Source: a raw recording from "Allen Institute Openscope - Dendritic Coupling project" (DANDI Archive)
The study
Awake, head-fixed mice, free to run on a wheel, watch Gabor-patch sequences or natural movies to which they were habituated; later sessions violate the patterns. Two depths of visual cortex are imaged at once to ask whether coupling between apical dendrites and cell bodies depends on how well visual input matches predictions.

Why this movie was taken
It is one excerpt of many recordings, not chosen for what it shows, so it may be uneventful. Male mouse 690226 (Cux2-CreERT2;Camk2a-tTA;Ai93, 164 days old), posteromedial visual area; GCaMP6f in layer 2/3 pyramidal neurons (brighter when calcium rises with activity). Left: nominal depth 47 µm, aimed at apical dendrites (may include upper somata). Right: 163 µm, aimed at cell bodies. Bright cells can ghost at the same spot in the other panel. Clip 0 to 50.11 s, 160 frames, about 0.31 s apart, each averaging 3 raw frames (9.5 Hz), so brief events are blurred. Gabor sequences run throughout (four 0.3 s images, 0.3 s blank, every 1.5 s); surprise sequences at 7.9–10.6, 24.4–28.6 and 40.9–43.6 s. Recorded running speed is 0 cm/s throughout. Motion-corrected and denoised by the authors; contrast fixed separately per panel, gamma 0.7. Scale not recorded.

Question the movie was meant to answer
Which structures at each depth change in brightness, when, and is there any relation to the regular or surprise sequences or between the two planes?

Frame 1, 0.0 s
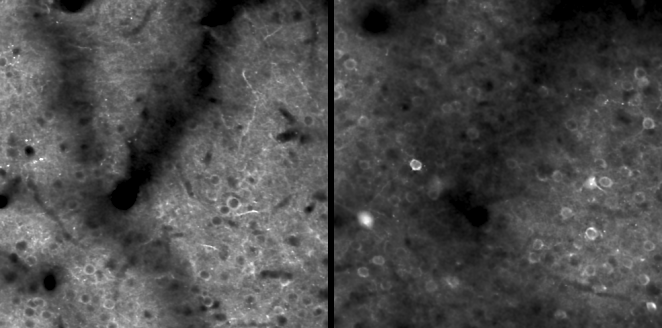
Layer 2/3 pyramidal neurons of the posteromedial visual area are being filmed at two levels. Their somata collect local and feedforward input, while their apical tufts near the pia are known to receive much of the long-range feedback that could carry predictions. Spikes open voltage-gated calcium channels in the soma and can back-propagate into the dendrites; tuft synapses can also raise calcium locally. GCaMP6f reports both, rising within tens of milliseconds and decaying over hundreds, so 0.3 s frames merge individual spikes. The experiment asks whether surprising Gabor sequences change how tuft and soma activity go together.

In the shallow plane, finely textured neuropil of intermingled neurites surrounds a few brighter dendrite- or axon-like segments, and ring-shaped somata show that this depth also reaches upper layer 2. In the deep plane, most somata are dim rings because GCaMP is largely excluded from the nucleus. Blood vessels, which lack the indicator, leave dark gaps and shadows in both planes. One deep soma is bright throughout, nucleus included, with thin processes radiating from it; it may be firing strongly, or be overfilled with indicator, as in stressed cells. A single frame cannot separate activity from expression, so this is only a baseline, probably with sparse firing in a stationary mouse.

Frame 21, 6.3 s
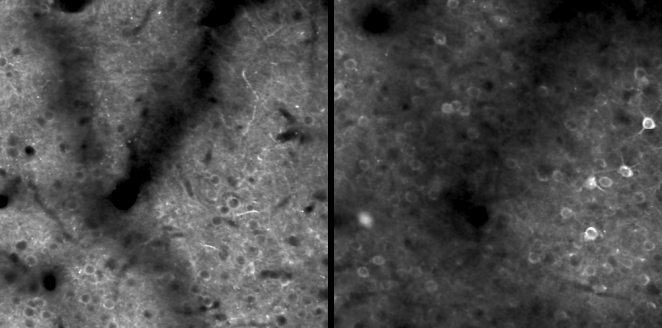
The deep layer 2/3 neurons fire sparsely and at different times, as is known for this layer, all during regular sequences before the first surprise. The filled soma proves active: near 2.2 s it flares and its dendrites light up with it, probably because a spike burst back-propagated into them. The dendrites fade within about a second, while the soma dims over several seconds to below its starting level. Thin dendrites clear calcium faster thanks to their high surface-to-volume ratio; indicator in the nucleus, where calcium lingers, would slow the soma's decline and fits the overfilling suspected earlier.

A ring-shaped neuron bright at the start has returned to baseline by about 2 s. Two adjacent somata peak around 4–4.5 s and are weakening when two other neurons, with short processes visible, become active from 5.7 s. One of these, near the field's edge, fires at 5.7 s and again by 6.3 s; two tiny shallow points beside it light with it, possibly its own dendrites crossing the upper plane.

In the shallow plane, an upper layer 2 ring-shaped soma brightens near 1.3 s. Small patches beside the vessel shadows brighten briefly near 3.2 s, possibly local dendritic calcium, but no deep soma visibly matches them.

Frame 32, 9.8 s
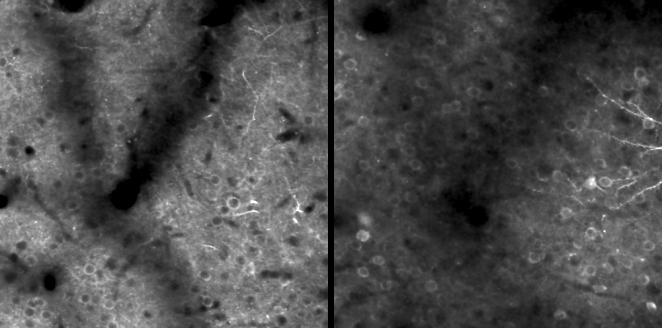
A dendrite-wide calcium event runs through the shallow plane as the first surprise begins. Between 7.9 and 8.2 s, several separated branches brighten together, with one thick segment strongest. They peak near 8.5 s and are close to baseline by 9.1 s, while a neighbouring bright dendrite barely changes. This synchrony probably reflects back-propagating spikes, or a dendritic spike, in one neuron rather than shared neuropil input. Two deep somata peak with it at 8.5 s and two more at 8.8 s, but no visible trunk ties any of them to these branches.

The two neurons active at 6.3 s have meanwhile decayed. By 9.8 s, deep dendrites converging on the field's edge light up together, so their soma probably fired just outside it, while a different branched shallow dendrite is bright.

Activity thus clusters within the surprise, but one occurrence cannot show causation. In a related version of this task only the fourth image is unexpected [PMC10860604]; if so here, it appeared near 8.8 s, after the dendrites and the first somata had already begun to rise.

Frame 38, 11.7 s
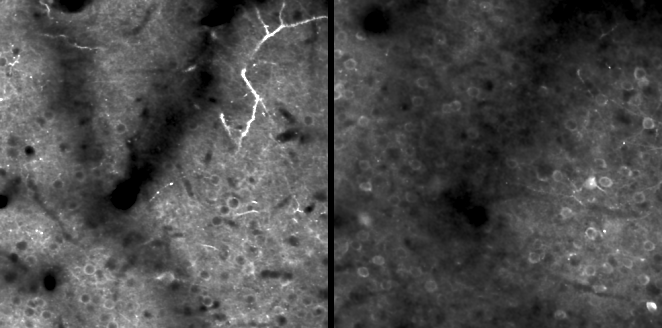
One shallow neuron now undergoes the strongest dendritic event so far. Its faintly visible branches begin brightening by 10.4 s, just before the surprise ends, then rise steeply together by 11.0 s and stay bright through 11.7 s, with spine-like points lit alongside. A single spike's calcium should already be fading, so repeated spiking or a prolonged dendritic spike is more likely. No deep soma shows a matching sustained rise, but its parent soma may lie outside the field or at another depth.

The deep dendrites converging on the field's edge peak near 10.1 s and are nearly gone by 11.0 s. Several scattered deep somata brighten at 10.4 s; most fade quickly, while one at the field's corner stays bright longer. Three of them had also flared at 8.5–8.8 s, so these cells fire twice within this surprise. At 11.3 s, another deep dendrite and a shallow branch flare together, without a visible connection. Beaded processes, probably axons, also light up near a vessel from 11.0 s.

The large dendritic rise straddles the return to regular sequences at 10.6 s, so it could be a late surprise response, a response to the familiar sequence, or spontaneous.

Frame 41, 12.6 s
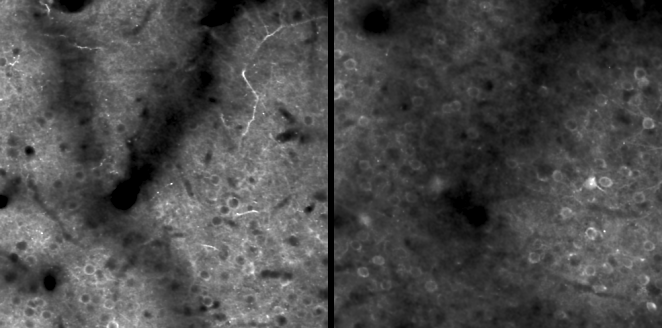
The strongly activated shallow dendrite is now clearing calcium, so its driving spikes have probably stopped. All its branches dim together from 11.7 s. The oblique side branch and most spine-like points are nearly lost by 12.6 s, while the main branch still stands out. Faster clearance from thin processes could explain this, though the main branch also began brighter, saturating the display. As it fades, a second group of separated shallow branches rises together from 11.7 s and peaks at 12.0 s, probably another neuron's arbor firing in turn.

A possible soma–dendrite pair appears beside the large vessel. Thin shallow processes and a blurred, soma-sized deep spot at almost the same lateral position begin brightening at 12.0 s and peak at 12.3 s. By 12.6 s the processes are nearly gone while the spot is still fading. Their different shapes argue against simple ghosting, so one neuron's soma and dendrites may be active together, but no trunk is visible.

The deep corner soma and another soma, active through 12.0 s, are also fading. All this occurs during regular sequences, so such coactivity does not require a surprise.

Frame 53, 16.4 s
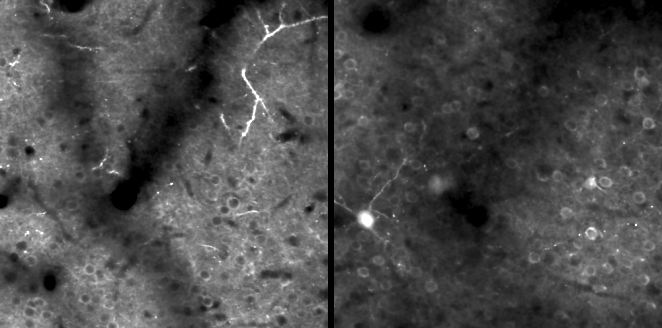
Two neurons fire strongly during regular sequences. The filled, radiating deep neuron, apparently the one that flared near 2.2 s, is dim until 14.5 s and then fires in two bouts. Its dendrites light from 15.1 s, peak at 15.4 s and partly clear by 16.1 s, then rise again at 16.4 s. Its soma holds most of its calcium between the bouts and steps up with the second. The large soma and its nucleus thus sum calcium across bursts that the thin dendrites keep apart. Short shallow processes almost directly above it follow the same course, strongly at 15.1–15.4 s and weakly at 16.4 s; they may be its tuft, since they look unlike a ghost of a round soma and do not share its slow signal.

The strongly activated shallow dendrite clears to baseline, then all its branches, including the oblique one, reignite between 16.1 and 16.4 s. This again suggests arbor-wide spiking in one cell, and shows that its large events need no surprise. A shallow soma at the field's margin also flares near 14.2 s.

Beside the large vessel, the suspected soma–dendrite pair brightens together again at 16.4 s, strengthening the case for one neuron or shared drive, though still no trunk connects them.

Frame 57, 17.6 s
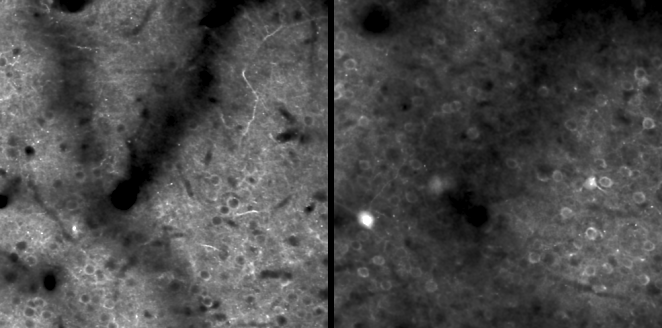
The neurons active together at 16.4 s now stop driving calcium and clear it at different rates. The strongly activated shallow dendrite is still bright at 16.7 s, drops steeply by 17.0 s, then fades more slowly, with its side branch weakest. The filled deep neuron's dendrites are almost back to baseline by 17.6 s, while its soma remains bright, as in its first flare; saturation hides any early decline there. The short processes above it are gone by 17.0 s, and the thin processes beside the large vessel fade by about 17.6 s, while their deep partner dims more slowly.

Several other short shallow branches fade over the same period, and a ring-shaped deep neuron peaks at 16.7 s before falling. This looks like a brief shared activation during regular sequences, perhaps common input or a network fluctuation. A single shared moment therefore cannot establish a soma–dendrite pair; the stronger evidence is that each proposed pair had already brightened together in earlier events, near 1 and 12.3 s beside the vessel and near 2 and 15.1 s for the filled neuron.

Meanwhile, a small shallow patch near a vessel shadow brightens from 17.3 s without its surroundings, probably local calcium or a neurite crossing the plane.

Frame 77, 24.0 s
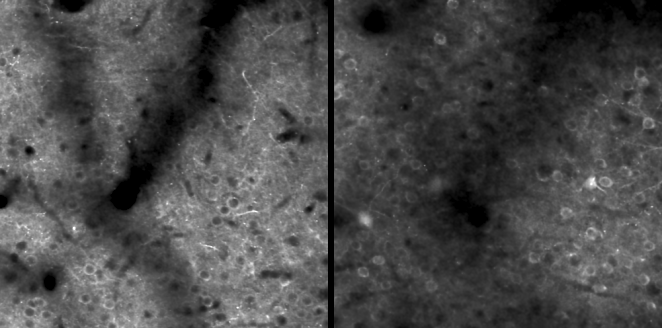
The filled deep neuron spends most of this interval recovering, then fires again just before the second surprise. Its dendrites are near baseline by about 18 s, while its soma dims gradually until 23.6 s, consistent with slow calcium clearance from a large, indicator-filled soma and nucleus. By 24.0 s several dendrites begin to light together and the soma brightens slightly, suggesting a new spike burst reaching the branches. Because the surprise begins at 24.4 s, this burst cannot be a response to it, even if its signal continues into the surprise.

Other cells remain sparsely active: one ring-shaped deep neuron is bright at 20.8 s, another below the filled neuron at 21.7 s, and each fades soon after. Deep dendrites converging near the field's edge brighten weakly from 22.4 s, peak together at 23.3 s and are dim again by 24.0 s; they are probably those active near 10 s, now firing during regular sequences. A short shallow neurite brightens near 18.3–18.6 s, then again near 21.1 s, without its surroundings, so it probably belongs to one repeatedly active cell. The strongly activated shallow dendrite stays near its resting brightness.

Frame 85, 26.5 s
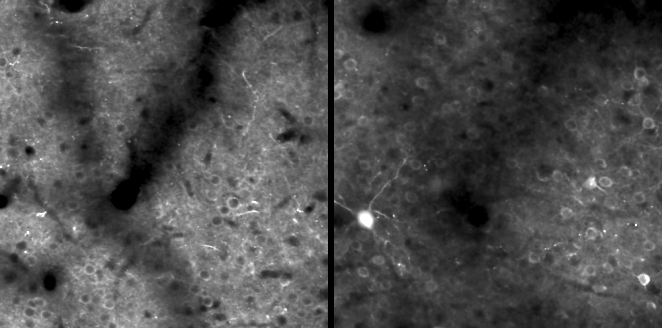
The filled deep neuron fires in two episodes. The first, under way before the 24.4 s surprise onset, lights its dendrites by 24.3 s; they peak near 24.6 s and mostly fade by 25.5 s while the soma stays bright. During the surprise its dendrites recover slightly at 26.2 s, then at 26.5 s light more strongly, down to lower branches, probably from a fresh, larger spike burst. The short shallow process almost directly above brightens only faintly with the first episode and strongly with the second, so its signal scales with the deep dendrites. This fits a tuft that weaker bursts reach poorly; in layer 5 neurons, small somatic events likewise often fade before the tuft [PMC6974354].

In the shallow plane, separated branches near a vessel shadow brighten at 24.3 s, peak at 24.6 s and again near 25.5 s, and fade by 26.2 s; they belong to the group that rose together at 12.0 s, suggesting one arbor's event. It starts too close to surprise onset to call a response. A small soma-like structure brightens by 24.9 s, then dims, and a shallow soma with a tapering process flares at 25.5–25.8 s.

A deep ring-shaped soma flares only at 25.2–25.8 s, and one near the field's corner from 26.2 s, both within the surprise. The cells respond at different times, not as a population-wide surge.

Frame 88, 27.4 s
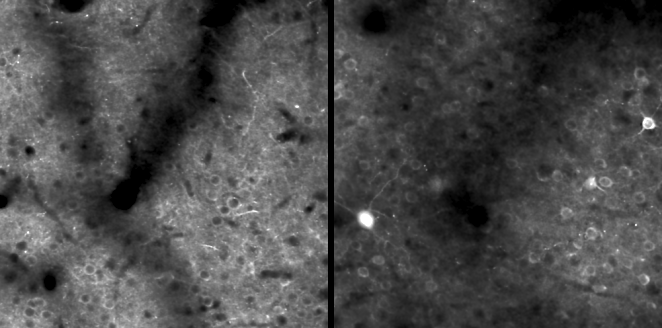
Another deep neuron now fires strongly during the surprise as two others wind down. A ring-shaped soma near the field's edge, one of the pair active at 6.3 s, is quiet until 26.8 s, begins brightening by 27.1 s and rises sharply by 27.4 s, with its proximal dendrites lit. The continued rise suggests several spikes, with calcium entering both soma and nearby dendrites. Its nucleus stays darker than the surrounding cytoplasm, as expected for a healthy cell and unlike the filled neuron. Two tiny shallow points to either side of its lateral position light with it at 27.1–27.4 s, just as they did when it fired near 6 s. They are probably its ascending dendrites seen in cross-section, although nothing visible connects them.

A soma near the field's corner, active from 26.2 s, fades steadily. The filled neuron's dendrites and the short process above it also dim quickly while its soma stays bright, so that burst has probably ended.

Beside the large vessel, the blurred deep spot brightens modestly near 27.1 s, and the thin shallow processes above it brighten weakly with it at 26.8–27.1 s, so that proposed pair again acts together. Firing remains staggered within this surprise.

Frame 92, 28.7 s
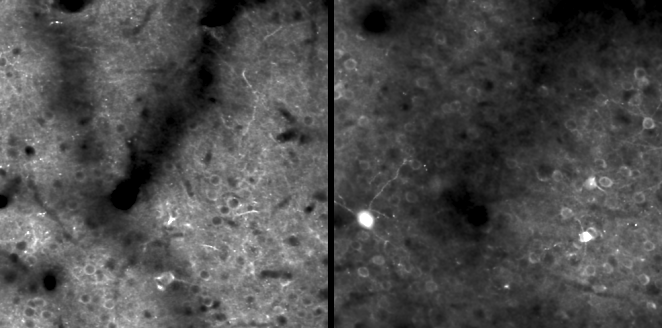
The surprise ends with a new cluster of activity in both planes. The edge soma falls sharply by 27.7 s and is near baseline by 28.0 s, so its burst was brief. A shallow patch beside the vessel shadow flares at 27.7–28.0 s and then fades, perhaps local dendritic calcium.

A deep soma begins to rise at 28.0 s and is bright by 28.4 s. In the shallow plane, a branching process and a polygonal outline with a tapering process, probably the upper layer 2 soma that flared at 25.8 s, begin brightening by 28.4 s and are stronger at 28.7 s. A deep point lies almost beneath the polygonal structure, but could be a partial ghost.

The filled neuron's dendrites relight only at 28.7 s, and the short shallow process above it relights too. This repeated pairing strengthens the tuft interpretation, although neighbouring neurites also brighten.

The cluster falls near the sequence's fourth image, but a similar cluster near 16.4 s accompanied regular sequences, so a surprise response remains unproven.

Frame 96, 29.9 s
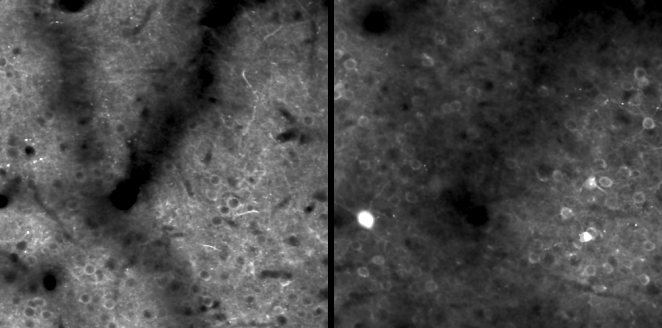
Calcium is now clearing from most neurons that lit up together at the end of the surprise, so their firing was probably brief. In the shallow plane, the polygonal structure and the branching process near the vessel have already dimmed by 29.0 s, drop steeply by 29.3 s and leave only faint traces by 29.9 s. The deep point beneath the polygonal structure is fading at 29.0 s and lost soon after, so it still cannot be told from a partial ghost. The deep soma that lit by 28.4 s stays bright, either firing on or clearing slowly.

The filled neuron's dendrites are strongest at 29.0 s, lower branches included, then fade almost completely by 29.9 s while its soma stays bright. The short shallow process above it is bright at 28.7–29.0 s and also gone by 29.6 s, so it keeps the dendrites' time course to within one frame rather than the soma's.

As these cells recover, small points beside a shallow vessel brighten from 29.3 s, probably axonal boutons or spines, and one deep soma rises modestly. Regular sequences have resumed, but this sparse activity shows no clear link to them.

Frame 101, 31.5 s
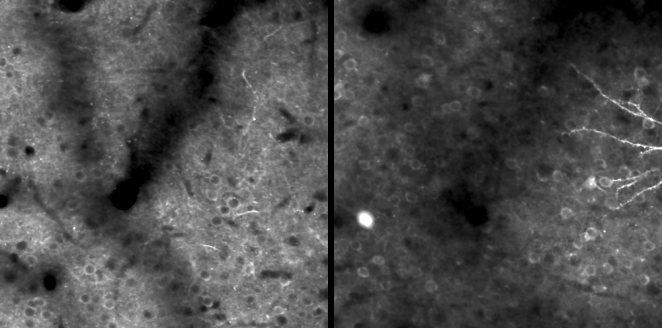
A neuron probably lying just outside the deep field now fires strongly and fills its dendritic arbor with calcium. At 30.9 s its branches are barely detectable. By 31.2 s several have appeared together, and by 31.5 s all are much brighter, strongest toward the field's edge, where they converge. This shared steep rise fits a spike burst back-propagating from one soma better than separate synaptic inputs, and the knobbly outlines suggest calcium-filled spines. They appear to be the dendrites active near 10 s during a surprise and near 23.3 s outside one. This larger event during regular sequences adds to the evidence that the cell needs no surprise.

No shallow structure rises with them. A short branching shallow process flares at 30.9 s, as do two short deep neurites, but all are fading by 31.2 s, so they probably belong to other cells.

Meanwhile, a compact, very bright deep soma, active since 28.0 s, loses about half its signal by 31.2 s and continues to dim, clearing its calcium after prolonged firing. The filled neuron's dendrites stay faint while its soma remains bright.

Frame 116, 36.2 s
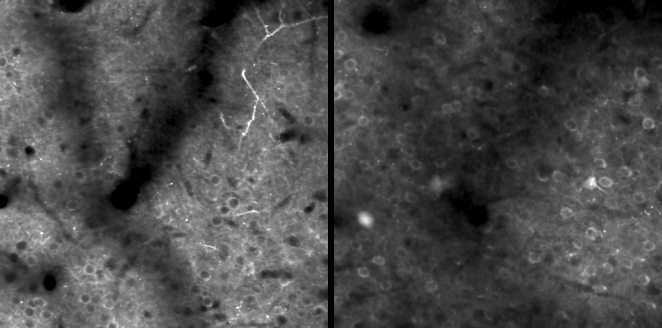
The neurons continue to fire in brief, staggered bouts during regular sequences, and an arbor-wide shallow event ends the interval. By 36.2 s several shallow branches are bright together, apparently those of the strongly activated dendrite. They were near resting brightness at 35.3 s, so spikes or a dendritic spike probably filled the arbor within a second. This is another large event in that cell without a surprise. Beside the large vessel, the thin shallow processes and the blurred deep spot rise together from 35.6 s and peak at 35.9 s; by 36.2 s the processes are already fading while the deep spot lingers. This repeats their earlier pattern and supports their being one neuron's dendrites and soma.

Earlier, the edge dendrites clear most of their calcium by 32.1 s. The ring-shaped edge soma among them flares at 31.8 s and fades by 33.1 s; its later peak, and its firing at 27.4 s without these dendrites, show that it is a separate cell. Two neighbouring upper layer 2 somata light together by 32.8 s and recover by 34.0 s, perhaps through shared input, with no matching deep somata. The filled soma dims slowly without visible dendrites, consistent with prolonged calcium clearance after firing has stopped.

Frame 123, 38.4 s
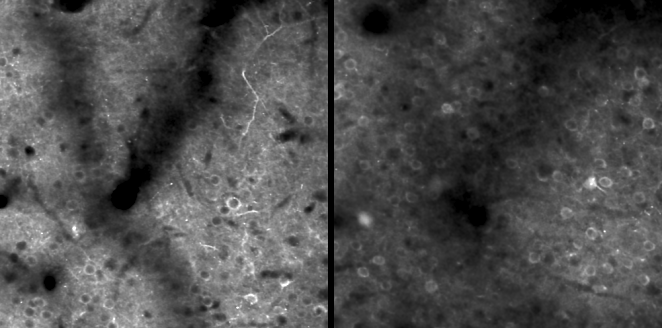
The strongly activated shallow dendrite fires its largest visible event yet, again during regular sequences, so this cell clearly needs no surprise. Its partly lit arbor at 36.2 s jumps to saturation by 36.6 s, with the side branch, the oblique branch and spine-like points all lit. It stays bright at 36.9 s, then calcium clears, leaving it much dimmer by 37.8 s. The oblique branch brightens more than in the earlier events, so stronger spiking, or a dendritic spike, probably carried more calcium into the thin branches. Thin deep segments appear at 36.6–36.9 s at the same lateral positions and are probably ghosts, not linked deep dendrites.

Other cells follow at different times. A short shallow neurite flares at 36.9 s, a tapering shallow soma or dendritic base lights at 37.2 s, and an upper layer 2 ring-shaped soma brightens at 38.1–38.4 s with one deep soma. The filled deep neuron's soma keeps fading gradually without visible dendrites, still clearing calcium after its earlier bursts, while the blurred spot beside the vessel also dims away.

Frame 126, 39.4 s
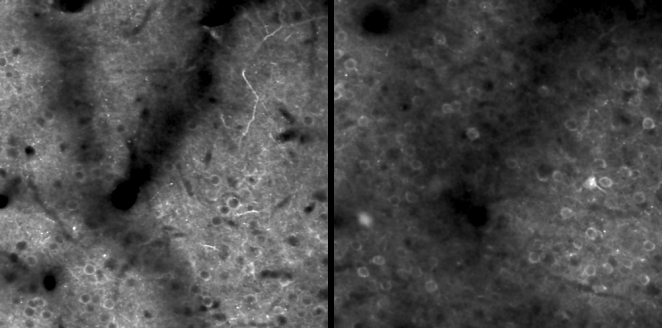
Activity passes to a new set of neurons as the previous ones recover, still during regular sequences and before the third surprise. The upper layer 2 ring-shaped soma and two shallow structures below it, bright at 38.4 s, have lost most of their signal by 38.8 s, so their firing was probably brief.

In the shallow plane, a triangular structure with short processes, squeezed against the large vessel's shadow, lights by 38.8 s, peaks at 39.1 s and is dimming by 39.4 s. It may be a dendritic branch point or a small upper soma taking in calcium during a short spike burst. One deep soma follows the same time course and another flares only at 38.8 s, but neither lies beneath it. Their coincidence could reflect shared input or chance, and gives no evidence of soma–dendrite coupling.

The strongly activated dendrite remains near rest, while the filled deep neuron's soma is still above its resting level several seconds after its dendrites went quiet, consistent with slow calcium clearance.

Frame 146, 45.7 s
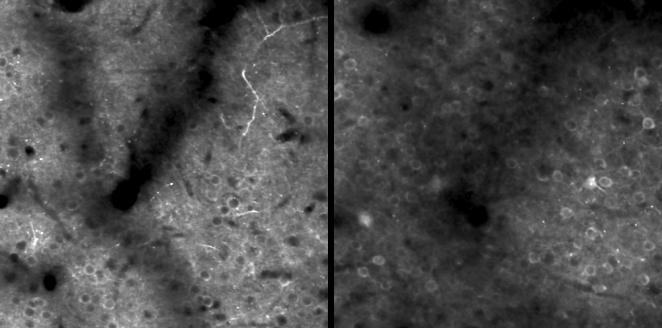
The strongly activated shallow dendrite fires at the onset of the third surprise and again after it. Its branches begin to brighten at 40.6 s, just before the surprise starts at 40.9 s, and by 41.0 s the whole arbor is lit, side and oblique branches and spine-like points included; most of this calcium has cleared by 42.5 s. The rise began too early to be a response to a violated pattern. With regular sequences back, the same branches light again from 44.8 s and peak at 45.1 s, slightly less brightly. With its events near 11.0, 16.4 and 36.6 s, and none in the second surprise, this cell shows no consistent preference for surprise.

Deep neurons remain staggered. One soma flares at 40.0–40.3 s, before surprise onset, and a crescent-shaped neighbour is bright then and again to 41.6 s. Several separate thin shallow processes light near 42.9 s, within the surprise, and are gone by 44.8 s. The edge soma fires strongly at 43.8 s, just after the surprise, with its shallow points.

Near 45.1 s, in regular sequences, three other elements join the arbor. The filled deep neuron fires again, its dendrites weakly lit and its shallow processes only faintly, and the vessel-side pair brightens in both planes. A fine shallow process that lights only by 45.7 s is too late to be the filled neuron's tuft.

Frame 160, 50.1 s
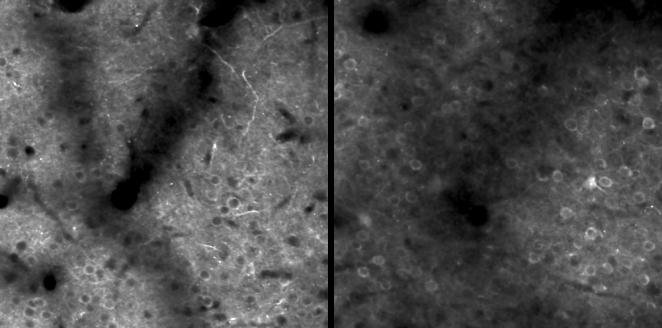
The strongly activated shallow dendrite fires again during regular sequences. It clears its earlier calcium until 47.9 s, then at 48.5 s its main, upper, side and oblique branches are all bright; by 49.5 s most of that calcium is gone. This rapid arbor-wide rise again suggests a spike burst or dendritic spike, and no deep soma rises with it. A thin process crossing the vessel's shadow toward this arbor stands out most at 50.1 s, as the arbor fades, so it probably belongs to another neuron.

The filled deep neuron's soma dims gradually after its 45.1 s burst. The fine shallow process nearby instead peaks at 46.0 s and fades by about 47.3 s, so it probably belongs to another cell. The edge soma fires once more at 46.9 s with a weak rise in its shallow points. A shallow patch flares repeatedly from 47.3 to 49.2 s, and isolated deep somata brighten at 47.6 s and 49.5 s without matching shallow structures.

Across this clip, cells fire sparsely and some arbors activate as units. No consistent surprise response is visible, but three deep somata repeatedly brighten with shallow processes near or above them, which suggests soma–dendrite coupling even though no trunk is seen.

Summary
Layer 2/3 pyramidal neurons in this stationary mouse fire sparsely and at staggered times. Spikes, and sometimes local dendritic events, admit calcium that GCaMP6f reports. A filled deep neuron lights its soma and dendrites together near 2.2, 15.4, 16.4, 24.6, 26.5, 28.7–29.0 and, weakly, 45.1 s. After a burst its dendrites lose about half their signal within 0.3–0.6 s, but its soma fades with a time constant of roughly 4–5 s and is still bright at 36.2 s. It is dim at 14.2 and 50.1 s, so much of its brightness is activity rather than expression alone. Other deep cells fire briefly, such as the edge soma (5.7–6.6, 13.2, 27.4, 31.8, 43.8 and 46.9 s) and a dendritic arbor (10.1, 23.3 and 31.5 s).

In the shallow plane, one arbor repeatedly activates as a unit, near 11.0, 16.4, 36.6, 41.0, 45.1 and 48.5 s, probably through back-propagating spikes or dendritic spikes. Its soma is never identified. A second group of branches acts together near 12.0, 16.4, 18.0 and 24.6–25.5 s. Loose clusters spanning both planes appear near 16.4, 28.4–28.7 and 45.1 s.

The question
Largely yes for what changes, when, and how the planes relate; for surprise, no relation is visible. Shallow dendritic branches, short neurites and some upper somata change, and deep somata with dendrites. The repeating shallow arbor never responds clearly to a surprise: its 41.0 s event begins at about 40.6 s, before that surprise, its 11.0 s event straddles the end of the first, and the other four fall in regular sequences. The filled neuron fires in and out of surprises. Three deep somata flare twice in the first surprise (8.5–8.8 and 10.4–11.0 s), but not in a matching way in the later ones. About 25% of shallow and 23% of deep rises begin in surprises, which fill about 19% of the clip; time-shifted controls give values that high often enough that this is not distinguishable from chance. Image-by-image locking cannot be judged at this sampling.

Between planes, three pairs repeat. Short shallow processes around the filled neuron follow its deep dendrites (r about 0.8–0.9), strongly with large bursts and faintly with weak ones. Thin processes beside the large vessel rise with a blurred deep spot near 1.0, 12.3, 16.4, 26.8, 35.9 and 45.1 s. Two shallow points beside the edge soma light with its larger events. Their shapes or positions differ from ghosts. The first two pairs also covary in another recording of this field a day earlier. They are probably somata with their own dendrites, but no trunk is visible and shared input is not excluded. None of the three needs a surprise.

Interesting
1. The filled neuron's soma clears far more slowly than its dendrites (clear in the images), so it sums bursts that the dendrites keep separate. Its undimmed nucleus may store calcium or buffer it with excess indicator; continued low-rate firing is another possibility. Nucleus-filled GCaMP neurons can have abnormal spontaneous activity [PMC9699699], so this cell may not be typical. Targeted electrical recording with calcium imaging would separate these, and a nuclear marker would test indicator filling.

2. The filled neuron's main shallow process scales with its bursts: strong at 15.4 and 26.5 s, faint at 2.2, 24.6 and 45.1 s. Weak bursts may fade on the way up, as reported for layer 5 neurons [PMC6974354]; tuft input that boosts some bursts is an alternative. I am fairly sure of the grading, not the mechanism. Fast imaging of soma, trunk and tuft in one traced cell, with dendritic inhibition or NMDA-receptor block, would test it. The large shallow arbor, by contrast, lights its main, side and oblique branches in all six events.

3. Unrelated-looking cells brighten together near 16.4, 28.7 and 45.1 s without running; at 16.4 and 45.1 s the large arbor, the filled neuron and the vessel-side pair all take part. Arousal fluctuations or shared input could cause this, but each also fires without the others, chance is possible and my confidence is low. Comparing population synchrony with shuffled traces, and with pupil size across many trials, would test it.

